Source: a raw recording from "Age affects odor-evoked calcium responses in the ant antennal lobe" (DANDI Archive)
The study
The authors image odour responses in the antennal lobe of living clonal raider ants (Ooceraea biroi) and compare young, nurse-like workers (about two weeks old) with older, forager-like workers (about two months old). Ants receive five general odorants and two alarm pheromones at 3% or 48% in paraffin oil, or the solvent alone.

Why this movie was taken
It is one recording of that collection, not chosen for what it shows: a 20-day-old worker of the young group given 48% isopropanol, a general odorant, triggered from 2.4 to 7.4 s. GCaMP6s (brighter when calcium rises) is in Orco-positive olfactory sensory neurons, whose axons end in glomeruli. Right lobe; up lateral, right anterior, though the picture may be rotated or mirrored. Top row: mean of 4 planes 25-70 µm deep; bottom: 4 planes 85-130 µm deep. Left: fluorescence; right: change from the mean of the first 3 volumes (dark grey none, brighter a rise, black a fall). 40 two-photon volumes, 1.21 s apart, 0-47.18 s; 0.385 µm per pixel. Only 8 of 33 planes are used, so glomeruli elsewhere are missed. Planes are aligned in x and y only; depth shifts can cause mottling, and bleaching slow dimming.

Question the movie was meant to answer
Does calcium in the sensory axons change around the isopropanol stimulus, and if so where, when and in which direction?

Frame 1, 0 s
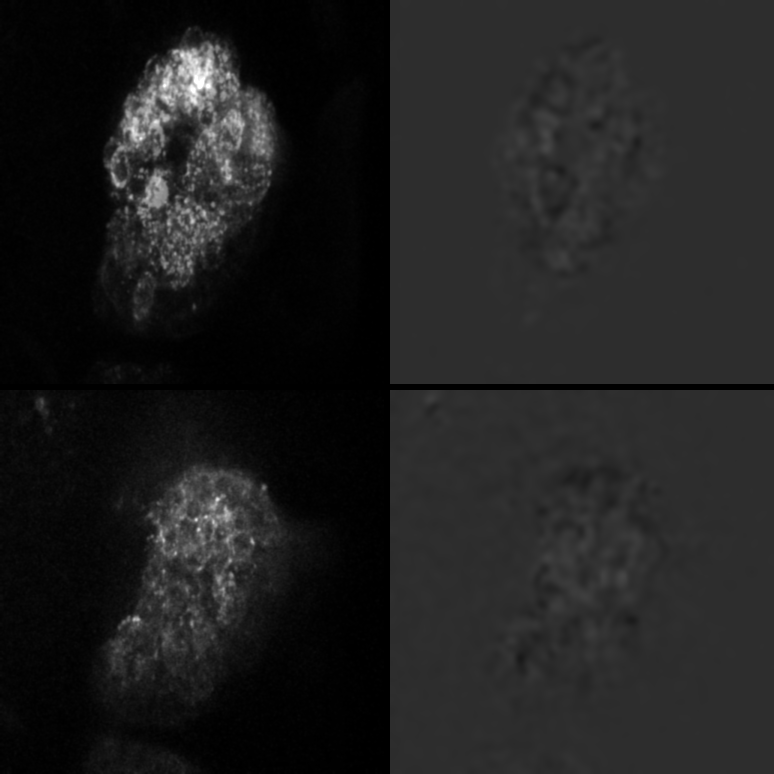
The antennal lobe is the ant's first olfactory relay, and here only the terminals of its Orco-positive sensory neurons are visible. These neurons send axons from the antenna into glomeruli, where they synapse onto projection neurons and local interneurons. In insects generally, neurons expressing the same odorant receptor converge on one glomerulus, so an odour becomes a spatial pattern of active glomeruli; clonal raider ants have about 500. Odour opens receptor-Orco channels in the antenna, spikes reach the terminals, and calcium entering there drives transmitter release and brightens GCaMP6s. Isopropanol at 48% will test which terminals are recruited, or perhaps suppressed, in this young worker.

For now the axons are at rest, before the stimulus. Resting GCaMP6s already outlines the lobe: superficial terminals form grainy clusters and rimmed, rounded glomeruli around a dim core, probably neuropil with few labelled terminals. The brightest terminals lie laterally, but resting brightness mixes sensor expression, axon density and basal calcium, so it does not identify the most active ones. Deeper terminals look dimmer, probably partly from light scattering. The change maps show only faint mottling with no glomerulus-shaped rise or fall, as expected for a volume that itself contributes to the baseline.

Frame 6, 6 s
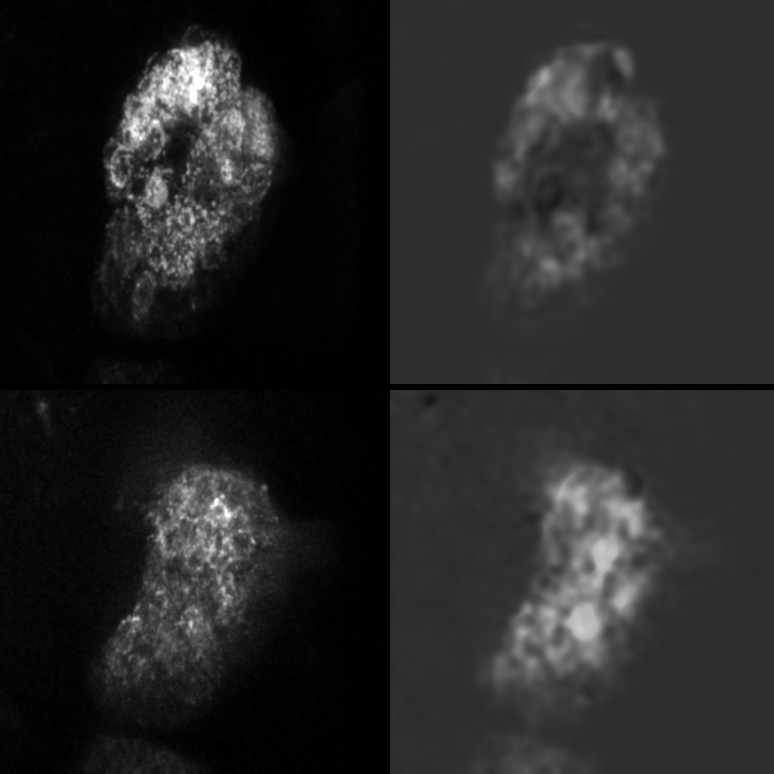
The Orco-positive axons are now taking up calcium, and the deep lobe is pulling ahead. After the trigger at 2.4 s the terminals stay within baseline mottling through 3.6 s, then gain roughly 10% at both depths at 4.8 s; by 6 s the deep rise exceeds 40% while the superficial one is still below 20%. The lag probably combines odour delivery, transduction in the antenna and GCaMP6s kinetics.

Two compact, rounded deep territories, one mid-lobe and one more medial, rise furthest, and both had started at 4.8 s. Their shape and size suggest single glomeruli, hence probably axons whose receptors respond well to isopropanol. Around them a weaker rise spreads over much of the deep lobe, which could be many receptor types weakly driven at 48%, although a depth shift or out-of-focus light may add to it.

Superficial terminals brighten along the lobe's margin, while the core stays nearly flat with a few darker patches, too irregular to call suppression. The brightest terminals at rest are not the strongest responders, as cautioned earlier. Medially, neighbouring labelled neuropil, probably the left lobe, has also risen by about a third at 6 s, which fits odour reaching both antennae.

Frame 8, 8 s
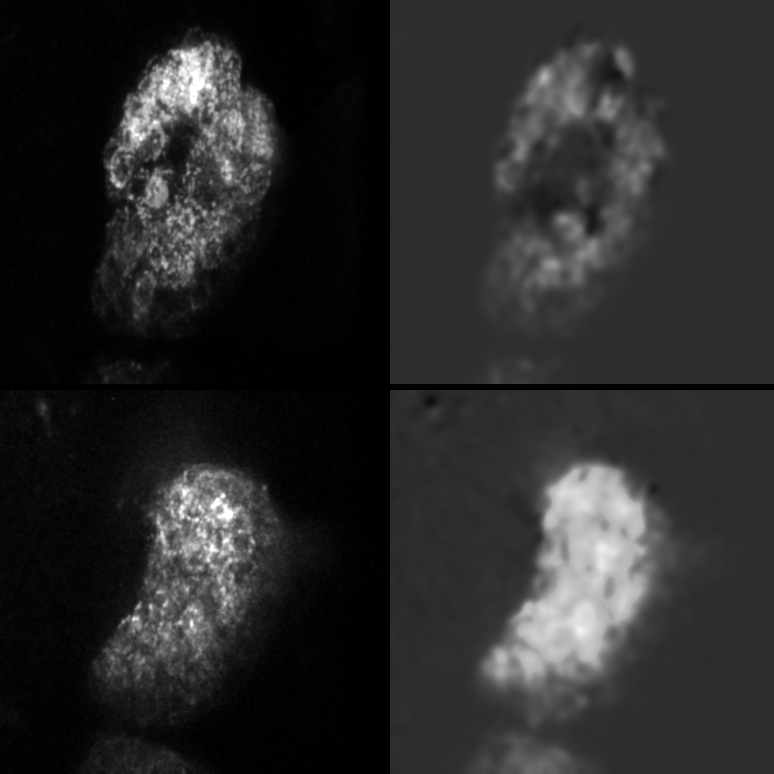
Calcium is still building in the deep Orco-positive axons, and the response has changed from a few leading glomeruli to nearly the whole deep lobe, whose average rise has doubled since 6 s to about 90%. At 7 s the weaker terminals between and lateral to the two early territories brighten and merge, and by 8 s only small gaps remain. The two territories stay the highest, so they probably contain the best-driven axons, with many other receptor types joining at this dose. The neighbouring lobe climbs in parallel, to about three quarters above baseline.

The rise continues past the end of the trigger at 7.4 s, probably through lingering odour and the slow binding and decay of GCaMP6s.

Most superficial terminals hardly gain further, but the medial ones keep rising, to over 40%, so the response differs by depth and region and is not a lobe-wide brightening. Some rimmed superficial glomeruli have changed appearance and small dark patches around the core have sharpened, suggesting a depth shift. That shift could alter the amplitude of individual deep glomeruli, so it is not yet clear that every one responds, and the patches are still weak evidence for suppression.

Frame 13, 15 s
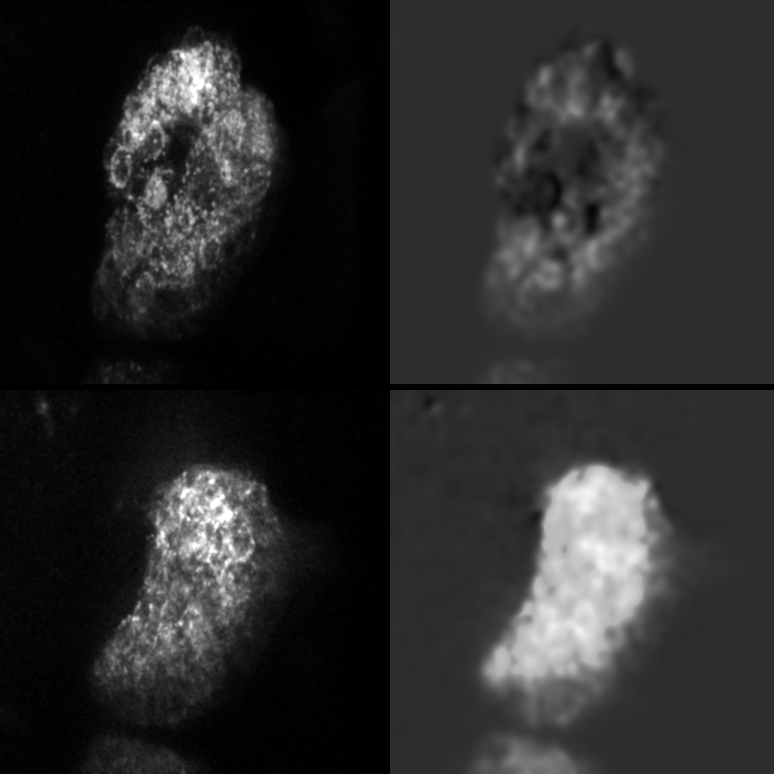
The deep Orco-positive axons hold a plateau instead of recovering. The last gaps largely fill by 11 s, the average rise peaks near 12 s at about 125%, and it is still close to that at 15 s, more than 7 s after the trigger ended. GCaMP6s decay alone would probably have shown some fall by now, so lingering odour or prolonged firing is likelier; in flies, intense odour leaves sensory neurons firing for several seconds after the pulse (PMC4994068). The mid-lobe territory stays among the strongest, but the medial one no longer stands out as its neighbours catch up.

Superficial terminals as a whole have passed their modest peak near 10 s. Their gain fades in patches, especially laterally, while the medial part stays near its maximum. Dark spots around the core deepen at 13 and 15 s, and rimmed glomeruli beside them look sharper, which favours tissue movement over suppression and keeps the deep amplitude of single glomeruli uncertain.

The neighbouring labelled neuropil, probably the left lobe, has more than doubled and is still climbing while the imaged lobe is level. That would fit odour reaching both antennae, though a shared shift could contribute.

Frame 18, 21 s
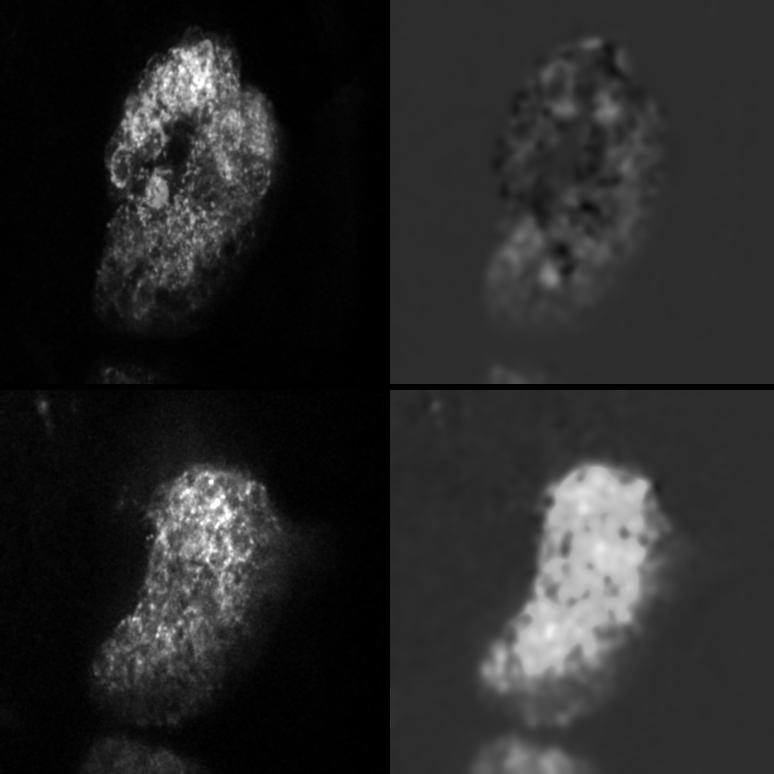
The deep Orco-positive axons are now letting calcium fall, slowly and not all at once. From 15 to 17 s their signal slips slightly and small gaps reopen, mostly along the posterior side and the medial end; by 21 s the average has lost almost 30% of its peak rise but is still about 90% above baseline. The early medial territory has fallen by about half, while a focus just posterior to it keeps most of its signal and becomes the strongest medial site; the mid-lobe territory is still among the highest. Different axons are therefore probably recovering at different rates. Calcium remains elevated more than 13 s after the trigger, probably through lingering isopropanol or continued firing, with a depth shift possibly adding to it.

Superficial terminals recover sooner: their modest gain has largely faded, persisting mainly in the medial part and a few spots. That could mean weaker drive, although bleaching would push the same way.

Superficial dark spots multiply abruptly at 18 s as deep gaps open, then recede by 19 s and stay few at 21 s, while the large dark patch beside the core weakens. Such a brief, shared jump points to tissue movement, further weakening the case for suppression. The deep gaps, in contrast, continue to spread, which fits a real decline.

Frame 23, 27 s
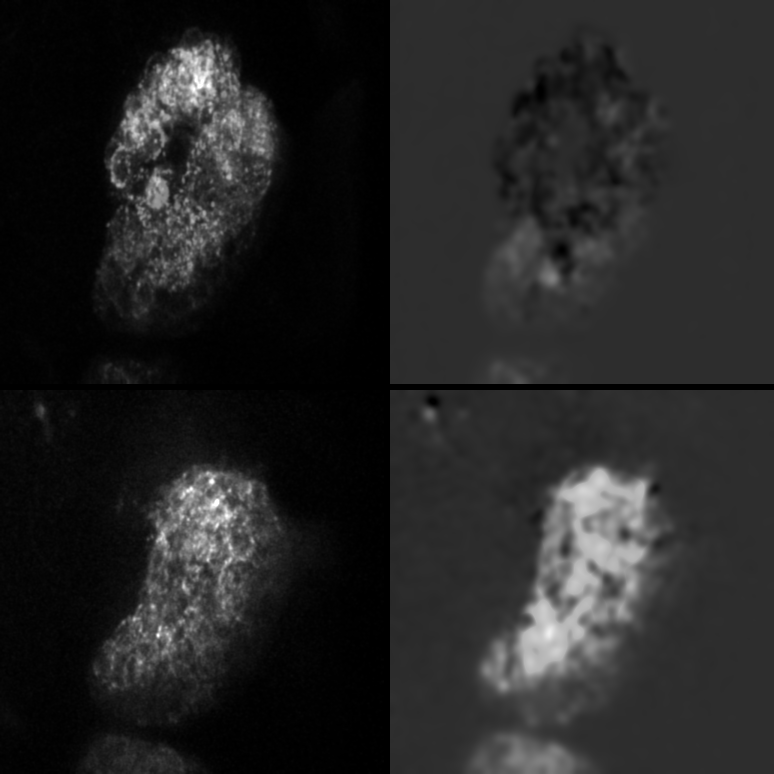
The deep Orco-positive axons are now clearing calcium, gradually and unevenly. Gaps widen along the posterior side, through mid-lobe and toward the anterior medial edge, until by 27 s the continuous sheet has broken into islands. The strongest island is the focus posterior to the early medial territory, still about 130% above baseline, while that territory is below 50% and the mid-lobe leader has fallen to less than half its peak; the lateral end now matches the latter. The axons that led the rise are thus not the ones that hold calcium longest. This could mean receptors with fast and slow responses to isopropanol, or lingering odour still driving some receptor types, although a depth shift could also bring different axons into these planes.

Superficial terminals in the lateral two-thirds slip a few percent below baseline from about 23 s, while the medial part keeps a small gain. Suppression or a post-odour undershoot is possible. However, the darkening is even and shallow, and the superficial outlines match their resting appearance well at 23-27 s, so bleaching explains it more simply than movement.

Beside labelled material outside the lobe, a paired dark and bright mark that came and went earlier sharpens abruptly at 23 s and stays, so some displacement remains and may carve some deep gaps.

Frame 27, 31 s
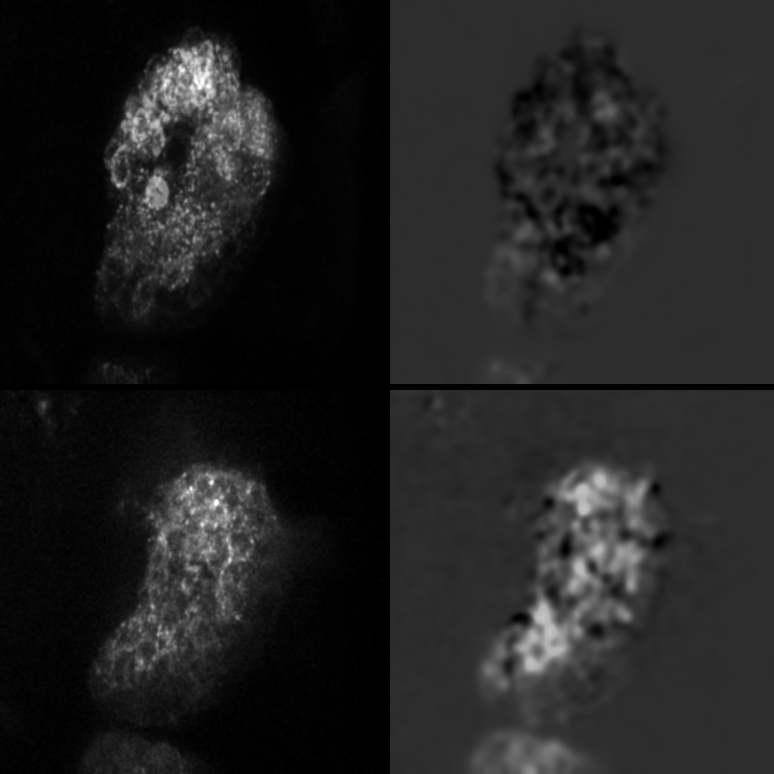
The deep Orco-positive axons keep clearing calcium, and by 31 s their signal is dimmer and broken into smaller islands, averaging about 30% above baseline. The strongest elevation remains in the late focus posterior to the early medial territory, which itself is nearly back to rest; weaker islands persist at mid-lobe and the lateral end. Recovery is incomplete nearly 24 s after the trigger. The neighbouring lobe is still about double its resting level, having held longer than the imaged lobe's average, which supports slow odour clearance or prolonged firing in both antennal inputs.

Not all the fragmentation is calcium loss. At 28 s a dark notch appears abruptly at the posterior edge of the late focus and a hole opens inside it, while superficial mottling sharpens. Movement probably contributes, although the hole could also reflect a glomerulus with sparsely labelled neuropil inside.

Superficial axons lose their remaining medial gain, and dark patches medial to the core deepen as a nearby glomerulus looks rounder, again favouring a depth shift plus bleaching over suppression. The paired mark outside the lobe largely vanishes at 31 s, so that displacement was not permanent.

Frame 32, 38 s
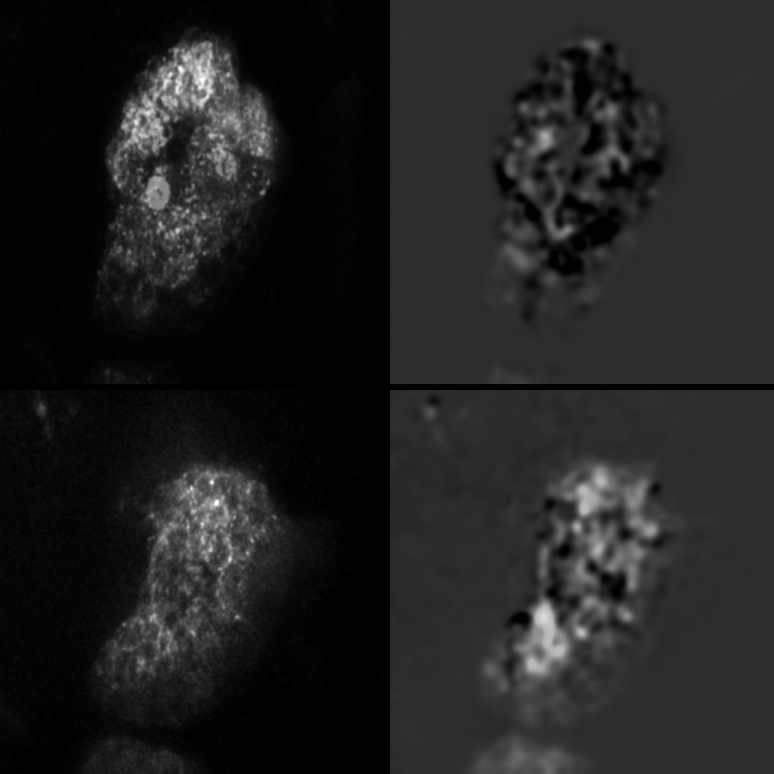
The deep Orco-positive axons continue their slow recovery, with the strongest remaining calcium signal in the late focus posterior to the early medial territory. It is still about 70% above baseline at 38 s, about 30 s after the trigger, whereas mid-lobe islands shrink and break apart and both early territories approach rest; the lateral end keeps weaker elevation. The neighbouring lobe dims too, which fits a shared odour input fading as isopropanol probably clears.

At 33 s the superficial mottling briefly almost disappears and several deep gaps fill, before both return by 34 s and sharpen again by 36-38 s. Such a quick shared reversal suggests the tissue moved closer to its baseline depth. Because the deep elevation persists then, a depth shift alone is unlikely to explain it. At that moment superficial terminals show a smoother, mild darkening of about 12%, more consistent with bleaching or a weak undershoot than with suppression of particular glomeruli.

The dark mid-lobe patch and changed superficial glomerular outlines at 38 s are therefore probably mostly movement. The paired mark outside the lobe has also returned, so alignment remains imperfect.

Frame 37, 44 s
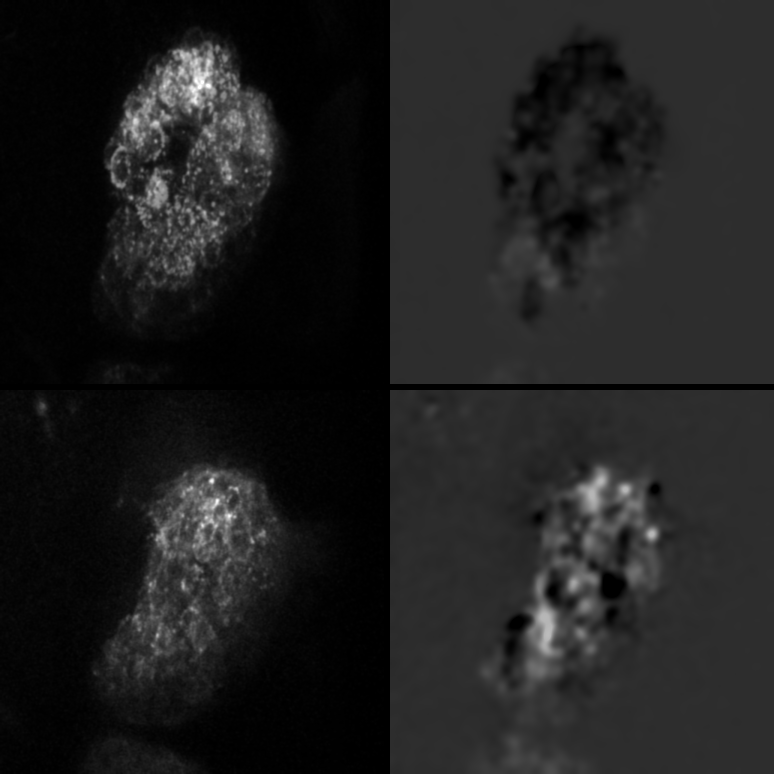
The deep Orco-positive axons still hold a little raised calcium about 37 s after the trigger, averaging just over 10% above baseline, but the late medial focus is now losing it. Its signal dims and narrows to a strip by 44 s, while the lateral end changes less and now rivals it; the two territories that led the rise are close to rest. The neighbouring lobe also dims further, consistent with isopropanol slowly clearing from both antennae.

The superficial glomeruli regain rimmed outlines by 42-44 s as their mottling smooths out, suggesting that these planes have returned closer to baseline depth. Superficial axons then show a mild, widespread darkening, which fits bleaching or a slight undershoot better than suppression of chosen glomeruli.

Deep in mid-lobe, by contrast, rounded, glomerulus-sized dark patches sharpen at 44 s, about a third below baseline. One lies where bright strands ran at rest and a rimmed outline is seen now, so the deep tissue may still be cut at another level even though the superficial planes match again. A late local calcium fall remains possible, because this spot has dimmed steadily and not in jumps. The patches appear long after the stimulus, so they are not clear odour-evoked suppression.

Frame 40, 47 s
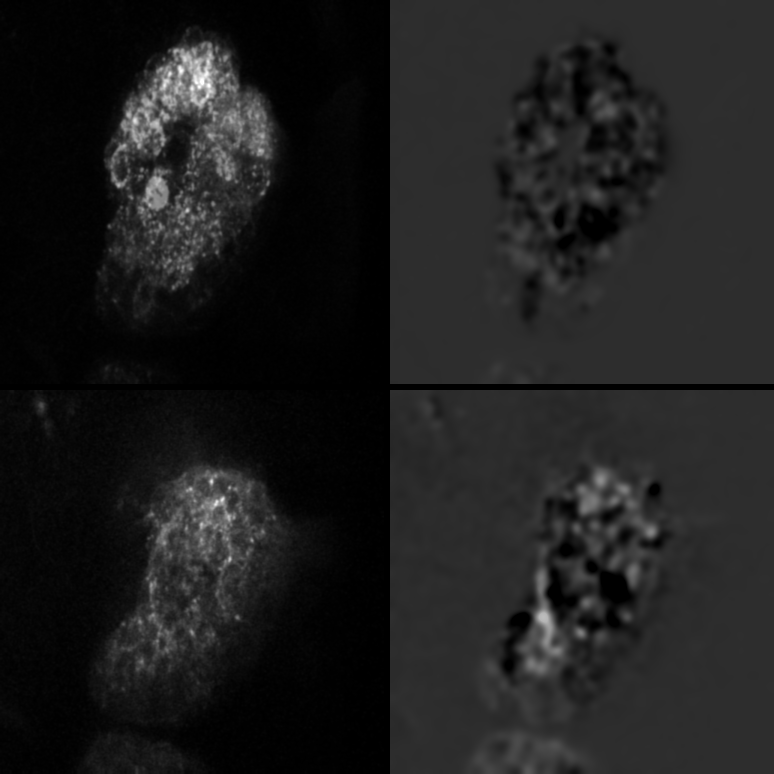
The deep Orco-positive axons end the recording with their average signal back near its resting level, nearly 40 s after the trigger, but unevenly. Through 46 s the lateral islands and medial strip dim slowly while staying above baseline, and the mid-lobe dark patches widen below it, so the two partly cancel. Superficial terminals keep their mild, even darkening of about 14%; if deep axons bleach similarly, some remaining calcium is hidden in that average.

At 47 s tissue movement probably dominates. Mottling sharpens superficially and dark patches spread deep, a superficial glomerulus medial to the core looks fuller and rounder, and the deep mid-lobe becomes a dim area with bright edges, as if cut at another level. The neighbouring lobe brightens slightly at the same moment, more likely from this shift than from a new odour response. The gradual widening before it leaves room for a local calcium fall, but not for clear suppression.

Overall, calcium rises from about 4.8 s at both depths, far more in deep axons, peaks near 12 s, stays high to about 17 s and then declines over the next 30 s. The broad early rise is the firmest response; individual glomeruli, late falls and final amplitude remain uncertain.

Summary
Orco-positive sensory neurons carry odour information from the antenna to glomeruli in the antennal lobe. Calcium entering their terminals drives transmitter release and brightens GCaMP6s. The axons were at rest until about 3.6 s, then took up calcium from 4.8 s at both depths. Two compact deep territories led at 6 s, and nearly the whole deep lobe had joined by 8 s, probably because 48% isopropanol weakly drives many receptor types. Superficial axons gained only about 20% on average, more medially, and recovered earlier, with much of the lateral part below baseline from about 23 s.

The deep axons peaked near 12 s at about 125% above baseline and stayed high to about 17 s, long after the trigger ended at 7.4 s, which suggests lingering odour or prolonged firing. Their signal then broke into islands by 27 s. The early territories faded first; a focus posterior to the medial one was strongest at 27-38 s. By 47 s the deep average was back near rest, with a medial strip and lateral islands still raised and mid-lobe patches below baseline. Tissue movement probably shaped many of the gaps and dark patches.

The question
Yes for a rise, no for a fall. Calcium rises around the stimulus: the onset at 4.8 s, the steep deep climb by 6 s and the nearly continuous deep elevation at 8 s show this clearly, against only faint mottling at 0 s. The rise is mainly deep, with a smaller superficial gain. Movement alone is an unlikely cause: four other ants of the collection given weaker or different odours show mottling but no broad deep rise above about 5%. Falls are not established. Those ants' superficial axons also end 10-20% dimmer, so the superficial darkening here needs only bleaching, and the deep mid-lobe patches at 38-47 s could reflect movement or a late undershoot. Individual responding glomeruli cannot be assigned securely, most planes are missing, and without a solvent trial in this ant the movie cannot show that isopropanol itself was the cause.

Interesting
1. The axons that rise first are not those that stay raised. The two early territories reached about half of their maximum by 6 s and had fallen to half by about 25 s; the posterior medial focus and the lateral end had reached only a quarter at 6 s and took until about 29-31 s. Receptors with fast and slow responses could explain this, or the tissue may have shifted. Confidence in the different time courses is moderate, but low in their cause; volumetric registration and repeated trials would test it.

2. The neighbouring labelled neuropil, probably the left lobe, rises from 6 s, keeps climbing to about 17 s and is still doubled at 31 s, outlasting the imaged lobe's average. This could mean prolonged input from both antennae; in flies, intense odour makes sensory neurons fire for seconds after the pulse (PMC4994068). Confidence in the shared elevation is moderate to high, but low in its cause. Stimulating one antenna while measuring odour delivery with a photoionisation detector would separate firing from lingering vapour.

3. Superficial axons gain briefly, then darken while deep axons remain raised. Weaker drive plus bleaching is the simplest account. Presynaptic inhibition, which sharpens responses in fly sensory terminals (PMC4994068), could shorten the gain. Confidence in inhibition is low; solvent trials, a calcium-insensitive reference marker and GABA-receptor blockers would test it.

